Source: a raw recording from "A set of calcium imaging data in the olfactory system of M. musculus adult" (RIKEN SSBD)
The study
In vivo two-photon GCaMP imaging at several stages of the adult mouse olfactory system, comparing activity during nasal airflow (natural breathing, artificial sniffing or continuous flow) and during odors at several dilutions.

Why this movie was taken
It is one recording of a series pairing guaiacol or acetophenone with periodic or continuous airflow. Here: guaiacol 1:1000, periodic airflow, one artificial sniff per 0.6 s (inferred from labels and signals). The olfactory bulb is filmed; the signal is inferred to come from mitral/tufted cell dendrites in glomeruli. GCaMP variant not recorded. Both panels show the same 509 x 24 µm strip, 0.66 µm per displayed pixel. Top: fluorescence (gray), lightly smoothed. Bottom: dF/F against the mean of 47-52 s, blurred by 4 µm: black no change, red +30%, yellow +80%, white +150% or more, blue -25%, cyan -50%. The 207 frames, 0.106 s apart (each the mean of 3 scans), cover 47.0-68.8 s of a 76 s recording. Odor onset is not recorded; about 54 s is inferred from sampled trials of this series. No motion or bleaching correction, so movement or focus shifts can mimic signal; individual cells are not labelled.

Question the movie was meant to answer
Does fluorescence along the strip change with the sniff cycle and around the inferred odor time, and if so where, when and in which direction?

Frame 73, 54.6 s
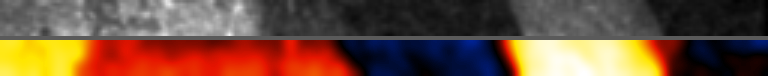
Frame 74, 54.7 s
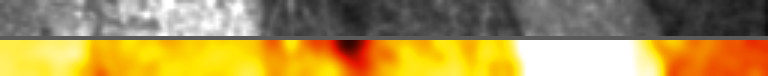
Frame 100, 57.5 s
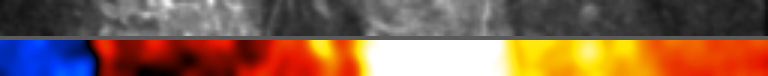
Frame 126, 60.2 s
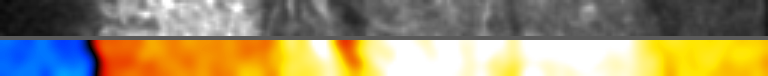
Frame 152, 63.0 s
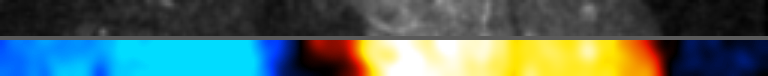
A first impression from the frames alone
An early, strong odor response is followed by complete loss of airflow drive, then by an overshoot. Seen: the outer tuft reaches about +80% at 54.6 s and +105% at 54.7 s, more than the main tuft. It loses its sniff rhythm and sits below its mean from about 57 s, then returns from 65 s with peaks growing to about +90%. Established: in other work, airflow and odor responses of sensory neurons share the cAMP cascade, and strong odor can drive these neurons into adaptation or depolarization block. Inference: one desensitized transduction pathway could abolish both signals together, and rebound sensitivity could explain the overshoot. Local GABAergic or dopaminergic inhibition is the main alternative.

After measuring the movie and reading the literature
Strong odor silences a glomerulus, then airflow-timed pulses overshoot
In one patch of a mouse's smell center, one input unit (a glomerulus) responds strongly to the first whiffs of guaiacol, then loses its sniff rhythm for about seven seconds and returns with pulses about twice as large as before, in both trials that could show it, while its neighbor keeps pulsing until the odor ends.

The cause cannot be tested in these data: no sensory terminals, doses, blockers, or odor trace. What follows separates what is seen from that.

Seen. Before odor, the outer tuft (A) brightens with each artificial sniff, as does its neighbor B. Guaiacol drives A to +80% and +102% at 54.6-54.7 s on the movie's own scale, ahead of B, although two other regions rise in the same frame. A then collapses: sniff amplitude falls to 0.03-0.08 of its baseline, and the level sinks below the normal trough. B pulses at full size until the inferred odor end near 60.3 s, so airflow and optics did not fail. From about 65 s A's pulses return and grow, to 2.1 times their original amplitude when the excerpt stops. This happened in 2 of 2 guaiacol periodic trials, which correlate at 0.984, and in 84 of 84 tiles of the tuft. The observation is confirmed in one glomerulus of, apparently, one animal; 'complete' loss is slightly too strong.

The other movies narrow the meaning. A is never silenced during acetophenone (0 of 3 movies), so the effect belongs to an odor-glomerulus pair. In the three strongly airflow-driven regions, sniff drive was lost just after odor in 5 of 5 excited region-odor pairs and kept in the one unexcited pair. Weakly driven regions break the rule: counting them, 6 of 9. Overshoot above 1.5 times occurred in only 1 of 5 pairs. C shows a comparable burst, near-silence and return under acetophenone in 2 of 2 periodic trials, but not in the continuous one.

Inferred. The best account (about 60%) is that strongly driven sensory neurons adapt or enter depolarization block, taking odor and airflow signals down together. Shallow first-sniff troughs in A and C fit saturation, but F adapts without them, and B and F lose their rhythm only after guaiacol ends. Inhibition inside the glomerulus (about 30%) is not excluded; published work supports both peripheral adaptation and adaptation in the bulb.

The overshoot is least understood. In A, pulse map and phase match the airflow response, favoring heightened airflow sensitivity. Yet C returns at 14-22 times an almost absent airflow signal, and D remains raised late in the guaiacol trial, favoring lingering odor. The first reader's shared-pathway explanation of both halves is thus possible but only partly supported.

The nearest opened paper, PMC4585128, reports peripheral loss of glomerular odor responses after long odor; post-odor inversion lasting seconds is also known. Left as new is only the loss and enlarged return of a sniff rhythm in one glomerulus, and the likely source, Iwata et al. 2017, which I could not read, may plot it.

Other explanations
1. Inhibition of terminals or dendrites inside the glomerulus (GABA-B, D2, GABA-A), about 30%; not excluded. For: below-trough calcium; PMC8474650 reports adapted output with stable input. Against: must be confined to A beside an unaffected B, depend on odor, and outlast odor by about 4.5 s, which an intraglomerular circuit could do.
2. Lateral inhibition from other glomeruli, about 7%. For: B is reduced to 0.63-0.69x under acetophenone. Against: B recovers at once; A is first strongly excited.
3. Depolarization block of the mitral/tufted cells, about 2%. Against: calcium falls below baseline (inference).
4. Artefact, <1%. Against: B, D, E still change in the same frames, A recovers, 144 repeats it, 84 of 84 tiles agree.
5. Overshoot from residual guaiacol rather than airflow. For: D is 1.8x baseline at frame 200; E's decay below 1.5x (frames 171, 173) is close to A's return; C under acetophenone returns at 14-22x a nearly absent airflow signal, which airflow rebound hardly explains. Against: E is at 0.7x while A still grows; A's pulse map matches its airflow map (r = 0.92, 0.89) and its phase relative to B moves only from -6/0 to +7/+5 deg.

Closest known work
NEAREST OPENED: PMC4585128 (passages): M/T glomerular responses fall after 30 s of odor while nerve stimulation still works, so the loss is peripheral. Same: excited glomeruli lose responsiveness. Differs: minutes, tested with odor, no airflow drive, no overshoot in passages read. Left as new, if the source paper does not report it: loss of the airflow rhythm and its about twofold return in one glomerulus with one odor.
PMC13066794 (opened in passages): mouse OB post-odor activity is anticorrelated with odor activity for seconds, attributed largely to bulb circuits; overlaps the post-odor silence, no separate airflow drive in passages read.
Lecoq 2009, PMC6666444: not openable; known only through a check as peripheral fast adaptation to strong odor in rat field potentials.
PMC6045664 (opened in passages): discusses depolarization-induced Na-channel inactivation limiting sensory neuron spikes.
PMC8474650 (opened in passages): adaptation in bulb output, stable input.
PMC11908152 (opened in passages): non-monotonic M/T glomeruli, modelled by inhibition, not rapid adaptation.
PMC7378796 and PMC3027679 (opened in passages): airflow/sniff locking without odor.
PMC4672005 (opened in passages): M/T adaptation across sniffs resembles lower concentration.
PMC7335155 (opened in passages): antagonism in odor mixtures.
Connelly 2015 (receptors underlie mechanosensitivity): citation only, seen in a check.

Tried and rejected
Whole-field artefact: rejected, neighbors differ in the same frames. Cancellation by spatial averaging: rejected, 84 of 84 tiles in both trials. Movement: no large shift during the silence; failed late A-B registration not used. 'A responds first': not unique, C and E tie. 'Bigger response causes silence': rejected by A under acetophenone. 'Every excited glomerulus loses airflow drive': rejected, 6 of 9 pairs; holds only for the strongly airflow-driven A, B and F. 'Silence is always followed by overshoot': rejected, above 1.5x in 1 of 5 pairs. 'Saturated first sniff predicts collapse': not general, F fails. Phase as proof of odor against airflow: indecisive. Overshoot in continuous flow: untestable. Ten searches found no report of odor abolishing then enhancing airflow drive; the likely source paper was unavailable.

